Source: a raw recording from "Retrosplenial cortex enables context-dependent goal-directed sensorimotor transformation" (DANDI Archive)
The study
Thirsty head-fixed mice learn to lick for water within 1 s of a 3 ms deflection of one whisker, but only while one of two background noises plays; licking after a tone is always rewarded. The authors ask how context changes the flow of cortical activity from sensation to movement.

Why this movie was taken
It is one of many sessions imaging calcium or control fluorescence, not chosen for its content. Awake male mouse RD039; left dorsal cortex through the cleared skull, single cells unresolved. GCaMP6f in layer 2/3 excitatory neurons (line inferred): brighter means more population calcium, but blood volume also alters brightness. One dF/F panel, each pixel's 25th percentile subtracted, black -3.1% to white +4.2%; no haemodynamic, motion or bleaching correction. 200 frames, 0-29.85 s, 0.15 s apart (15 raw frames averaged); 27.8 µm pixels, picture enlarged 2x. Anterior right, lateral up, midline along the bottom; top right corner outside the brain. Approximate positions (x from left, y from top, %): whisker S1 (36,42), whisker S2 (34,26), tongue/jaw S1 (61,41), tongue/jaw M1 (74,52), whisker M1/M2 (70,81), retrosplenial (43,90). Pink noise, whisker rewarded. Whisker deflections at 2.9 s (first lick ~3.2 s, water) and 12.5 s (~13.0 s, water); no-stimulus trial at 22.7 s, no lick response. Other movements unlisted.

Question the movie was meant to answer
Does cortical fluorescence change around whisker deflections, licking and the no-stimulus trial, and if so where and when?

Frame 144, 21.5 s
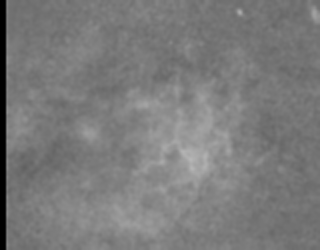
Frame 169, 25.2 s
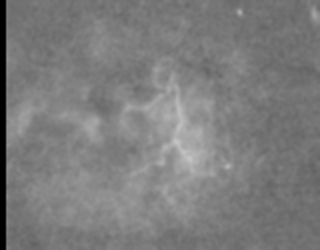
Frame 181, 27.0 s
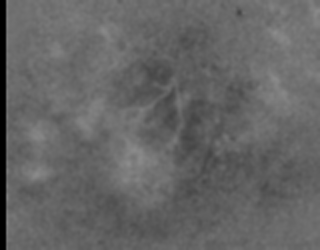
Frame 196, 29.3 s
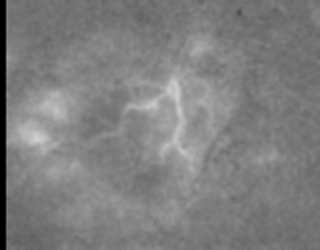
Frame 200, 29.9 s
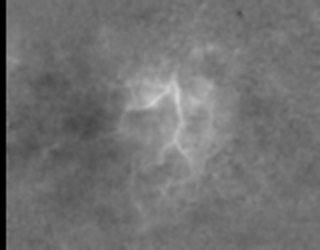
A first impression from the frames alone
Posterior cortex alternates between deep troughs and focal rebounds late in the movie. A compact dip is strong at 24.6 s and a deeper one at 28.1 s in nearly the same cortex. Bright patches are present in or beside that site at 28.9-29.3 s, and a further lull appears behind whisker S1 at 29.9 s. No dark arterial tree is seen with these dips. Such clear posterior alternation is not obvious in the early part of the movie. It may reflect a change to a quieter or less engaged state after seconds without reward, with alternating low and high excitatory firing. Behavioural state is not recorded here, and deep blood without vessel outline is not fully excluded.

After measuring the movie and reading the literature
Brief dark patches in resting visual cortex
In two recordings of one mouse, a patch at the back of the cortex, probably visual cortex, dims for about half a second to a second and recovers fast; it looks more like a local dip in nerve-cell activity than blood, but it is not confined to late, unrewarded time and resembles known resting fluctuations.

What could not be tested comes first: there is no blood correction, spiking, pupil, whisking or eyelid record in these files, so cause and calcium origin are inferred.

The two named dimmings are real. In cortex behind whisker S1, probably visual, fluorescence falls to -1.0% near 24.3 s and -1.7% at 28.5 s, climbs to about +1.2% by 29.2 s and is falling in the last frame. The first is a compact patch that enters from the posterior edge and shifts forward. The second starts posteriorly but merges with a broader central dimming. Clipping, repeated frames and image shift do not explain them.

Are they neuronal? The best evidence is the GFP control PB194: a detector of spatially local dips finds none in any of seven cortical boxes, while every GCaMP clip gives several. The dips also lack the dark arterial tree of the post-reward troughs: r is -0.13 to 0.13 for seven dips in two clips of this mouse, against 0.41 and 0.31 for blood-like troughs handled alike. That second argument is weak on its own. Three broad GFP dimmings also lack vessel texture, two of six posterior dips in the other session carry it (0.51, 0.31), and GFP can brighten just as fast. Mainly calcium is likely, not shown; one usable GFP clip is thin.

The claim about late, unrewarded time does not hold. Of three local posterior dips outside the blood-like trough in this clip, one is early, at 8.7 s, about 5.5 s after the first water; it stays grey because its surround is bright. In the other session of the same mouse, dips are spread over 30 s, one about 5 s after a rewarded lick. Fast variability is highest in the last five seconds, but two late events cannot show a changed rate. Nor is it purely posterior: similar local dips appear in central and tongue cortex. RD056 gave none at the same threshold and two in RD054 are unverified, so repetition stands at one mouse.

At all seven dips light change outside the brain, a crude movement proxy, is near its median, and it rises at licks. Stillness is therefore plausible, engagement unmeasured. A blink or change in visual drive could be the trigger.

The source paper, as read by keyword, analyses stimulus-aligned averages and pre-stimulus correlations and does not describe these events. The nearest paper I opened reports spontaneous calcium fluctuations at rest, with larger 1-4 Hz power in visual cortex than in running, and measures blood. What is left is a single-trial view of a drifting posterior dip in one mouse: a new case of a known kind.

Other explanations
1. Deep blood volume without vessel outline (about 20%). For: no correction; posterior blood-like trough of -1.8% at 5.4 s in this clip; GFP PB194 shows fast (3-frame rise 2.03% at 2.70 s) posterior dimming without vessel texture. Against: GFP dimming is broad and gives 0 local events in 7 boxes; central arteries are bright, not dark, during the first dip (centre r -0.49).

2. Blink, eyelid closure, gaze or light change as the trigger, still neuronal (about 15%). For: location, dark-bright order. Against: patch drifts, and the 28 s event spreads beyond visual cortex. Untested: no eye video.

3. Late disengagement or drowsiness with more troughs (about 10%). For: highest fast SD in the last 5 s; 2 of 3 local dips late. Against: dip at 8.7 s; other5 dips throughout, one about 5 s after reward. One clip has no power.

4. Movement or focus (under 5%). Shifts of 0.15 px or less; movement proxy at median.

5. Display or processing (under 5%): see tried_and_rejected.

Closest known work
Nearest: PMC10592480 (opened; Shahsavarani 2023): wide-field calcium plus haemodynamics in awake mice; strong spontaneous neuronal fluctuations during quiet rest, with visual cortex showing higher ~1-4 Hz power in rest than in locomotion (smaller than the frontal effect). Same: still animal, calcium, visual region, similar timescale. Differs: jRGECO, haemodynamics measured, frontal emphasis; no isolated posterior trough in the passages I read. Left as new: only the single-trial picture of a local posterior dip that drifts and rebounds, in one mouse.

PMC7758730 (opened; 2020): widefield 3-6 Hz power falls with engagement and for seconds after reward, globally. Same: the engagement/reward idea. Differs: 3-6 Hz lies mostly above this clip's 3.3 Hz Nyquist limit, and is global.

PMC5883328 (opened; Shimaoka 2018): V1 voltage depolarises then hyperpolarises with arousal; LM only hyperpolarises. Differs: linked to running/pupil, not isolated dips at rest.

PMC12894671 (opened): spontaneous 5-Hz bouts in V1 by voltage imaging. Differs: faster.

PMC5328594 (opened): spontaneous mesoscale GCaMP motifs in awake mice; general precedent.

PMC12119086 (opened): GFP haemodynamic occlusion can match sensor signals in size; supports rival 1.

PMC4686423 and PMC12632314 (abstracts only): local slow waves / OFF periods induced by manipulation.

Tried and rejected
- Regressing the posterior trace on one anterior region: flags many times in most movies, including GFP PB193, because blood-like troughs lag between regions; replaced by a spatially local, two-flank dip detector.
- Speed as a calcium signature: rejected (GFP PB194 rise 2.03% in 3 frames).
- Vessel texture as a decisive test: downgraded, because GFP PB194 dimmings lack it too. In a check the control gave 0.76 unsubtracted; flank-subtracted as for the dips it gives 0.41, a smaller margin.
- Posterior specificity: rejected; in other5 centre and tongue S1 give 11 and 13 events, more than the posterior 6.
- PB193 as negative control: edge flap and vessel-patterned dimming; not usable posteriorly.
- The 5.85 s main-clip event lies in the global vascular trough and is not counted.
- Could processing make it? The 25th-percentile offset is constant per pixel, so it sets what counts as 'dark' and helps hide the 8.7 s dip, but cannot make a transient. Averaging 15 raw frames into 0.15 s and 0.8 px smoothing cannot create a ~0.5-0.9 s patch; they hide faster timing. One plane of surface imaging mixes depths. The 30 s excerpt does create the 'late' impression, and cuts the last fall (inference).
- Patch areas printed in a check used an uncertain pixel scale and are not used.

